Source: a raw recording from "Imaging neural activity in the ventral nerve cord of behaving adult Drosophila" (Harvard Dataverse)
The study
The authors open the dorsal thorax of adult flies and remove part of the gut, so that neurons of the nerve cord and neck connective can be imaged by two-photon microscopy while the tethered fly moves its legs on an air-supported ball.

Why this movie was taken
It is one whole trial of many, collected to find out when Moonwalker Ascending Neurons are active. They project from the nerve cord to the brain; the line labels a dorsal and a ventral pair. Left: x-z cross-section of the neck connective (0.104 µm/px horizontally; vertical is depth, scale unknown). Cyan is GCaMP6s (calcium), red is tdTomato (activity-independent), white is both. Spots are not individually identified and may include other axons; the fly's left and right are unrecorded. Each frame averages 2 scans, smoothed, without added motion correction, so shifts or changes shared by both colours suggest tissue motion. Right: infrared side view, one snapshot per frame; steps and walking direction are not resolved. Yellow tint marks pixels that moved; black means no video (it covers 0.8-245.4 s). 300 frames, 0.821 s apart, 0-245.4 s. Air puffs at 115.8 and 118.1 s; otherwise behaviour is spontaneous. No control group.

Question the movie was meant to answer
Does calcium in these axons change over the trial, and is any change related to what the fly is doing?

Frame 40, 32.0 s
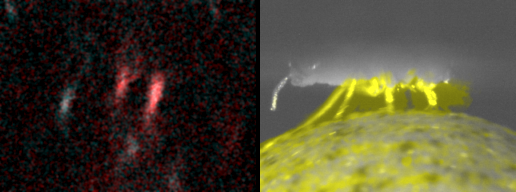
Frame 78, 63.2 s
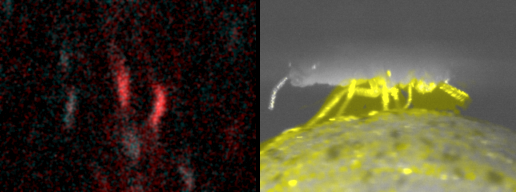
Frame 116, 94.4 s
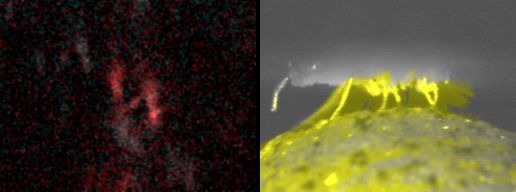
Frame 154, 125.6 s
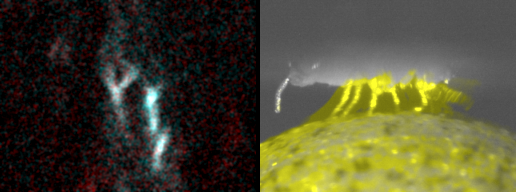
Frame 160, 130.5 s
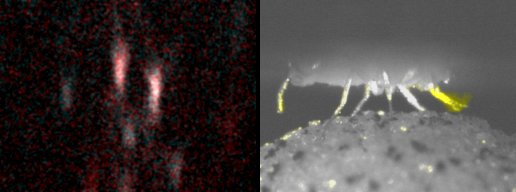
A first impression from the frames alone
Bursts may mark a reversal or change of drive on the ball rather than movement itself. Seen: several strong shared rises begin as the ball slows while the legs still move (about 5.7, 169.9 and 186.3 s) or just after near-stillness (209.3 and 226.5 s). Vigorous movement at 32.0, 63.2, 94.4 and 151.8 s comes with tdTomato-dominated axons. Inference: a ball that reverses must pass through zero speed, so a switch from forward to backward walking, or a push against the ball, would look like this and would explain why most stops and starts bring nothing. Background knowledge given in the notes links these neurons to pushing and backward walking. Direction is unresolved here, so this is a hypothesis.

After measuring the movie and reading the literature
Axon bursts tend to accompany partial ball movement
In four recordings from two flies, 21 of 27 calcium bursts in these neck axons began during or just after a moment when the ball moved only partly (about 10 expected by chance), but whether the ball reversed or was pushed could not be seen here; the source paper already reports back-and-forth ball jerks and pushing at such bursts.

What could not be tested comes first. The idea is that bursts mark a reversal or a push. Direction is lost here: matching ball texture works when the ball is still and fails when it moves. A push cannot be read from one snapshot per frame, and my ball-height measure, which showed no shift at onsets, was too noisy to count. The cause of the bursts is therefore untested in these movies.

The bursts themselves are real. GCaMP6s rose at 27 of 27 onsets in four trials from two flies. In the main movie tdTomato stayed flat on average and the two axons follow each other at r=0.986. In other trials tdTomato was less steady, up at 6 of 27 onsets and down at 4 of 27. Rises in tdTomato alone show no link to ball motion, so tissue movement is an unlikely source.

The moments the first reader named are in the pixels, but three onsets were left out. Slowing is not the rule: 3 of 27 ball drops carry a burst, and 1 of 44 partly moving frames at a stop is linked to one.

What holds is narrower. In the onset frame or the one before it, the ball was partly in motion at 21 of 27 onsets, against 9.6 expected from shifted behaviour; 5 of 6 in this movie and 16 of 21 in the other three. It survives correction over bands, thresholds and lags, though not over all the statistics I tried. Against it: the other fly 1 trial shows no clear excess, fly 1 loses it with a looser onset rule (5 of 13), none of 3 isolated partial movements brought a burst, and 213 of 242 partial frames brought none.

Each frame averages two scans and the tint sums 0.7-0.8 s of video. This averaging cannot by itself link two separate instruments, but it can make slow rolling, a short jerk, a reversal or part of a bout look alike, and with synchronisation good to about a frame it leaves the order of ball and calcium open.

The source paper (PMC6197219) has the missing direction: dMAN events accompany rapid back-and-forth ball rotations as the fly pushes down with six legs. PMC10076225 reports MAN encoding of pushing and backward walking. The reader's hypothesis is thus essentially published. I put pushing at about 60% for these bursts, inferred from print. Left over is a small contrast: stops and most partial movements bring no burst.

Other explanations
1. Reversal or backward walking as such: about 15%. For: PMC10076225 reports MAN encoding of both pushing and backward walking. Neither supported nor excluded here; needs signed rotation.
2. Some other correlate of partial motion, such as turning, slow walking or resuming movement: about 15%. For: onsets follow partial frames within movement (22 of 158) and at starts (6 of 37). Not separable with a tint.
3. Slowing or stopping: under 5%. Against: 3 of 27 drops, 1 of 44 partial frames at stops.
4. Chance or my choice of statistic: about 3%. Partial motion was one of seven statistics tried in a check. Correcting over 108 combinations of band, threshold and lag, none of 4000 shifts reached the observed maximum (z=5.69). This does not correct for the other six statistics, and there are only two flies.
5. Tissue motion or focus: about 2%. tdTomato rises taken as events show no excess (6 of 24 in each lag, null 5.0, p=0.38), and GCaMP6s alone does (17 of 28, null 6.3). Against: tdTomato changed at some onsets.
6. Air puff: explains at most one onset in the main movie (119.9 s, 1.8 s after a puff); the six puffs in MAN_170517_fly1_1625 were followed by no onset for 40 s or more.

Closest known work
Nearest: PMC6197219 (opened): same neurons and dataset, same association (back-and-forth ball rotation, pushing) with signed rotation in 5 flies. It has the direction that I lack. Left over here: only the small contrast that stops and most partial movements bring no burst, in two of its flies.
PMC10076225 (opened, keyword passages): MAN line in a later survey from an overlapping group; prominent encoding of pushing and backward walking, weaker for forward walking. Uses classified behaviours; no per-burst contrast in the passages read.
PMC7710706 (opened, keyword passages): circuits downstream of descending MDNs for backward walking, with ascending neurons responding to MDN activation; cites TwoLumps ascending neurons for touch-evoked reversal (that paper not opened).
PMC12222017 (opened, keyword passages): connectome of neck neurons; no MAN activity in the passages read.
PMC11446846 (title and abstract only): halting circuits.

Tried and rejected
Signed rotation from snapshots: match score 0.98-0.99 when still, 0.43-0.47 when moving, so direction unresolved. Ball height: two trackers, one unusable, one too noisy (left and right edges r=-0.05 and 0.04), failed on the right edge in fly 4 movies; no shift at onsets, not counted. Stops, starts, dips, mean speed, speed change: no enrichment at the middle threshold in the pooled set at conventional two-sided levels. Leg movement with a slow ball: main 50% against 6% (p=0.007, n=6), others 19% against 5% (p=0.02, n=21), but p=0.42 and 0.06 at the looser threshold; leg and ball tints correlate at 0.94-0.97, so not separable. Ratio against ball tint: r=-0.02 in main, 0.01, 0.27 and 0.01 in the others, so MAN_170521_fly4_1637 has a weak general link with movement. My first version spoke of 'brief' movement and 75%; the isolated movements (0 of 3) and the weak fly 1 trial led me to narrow both.

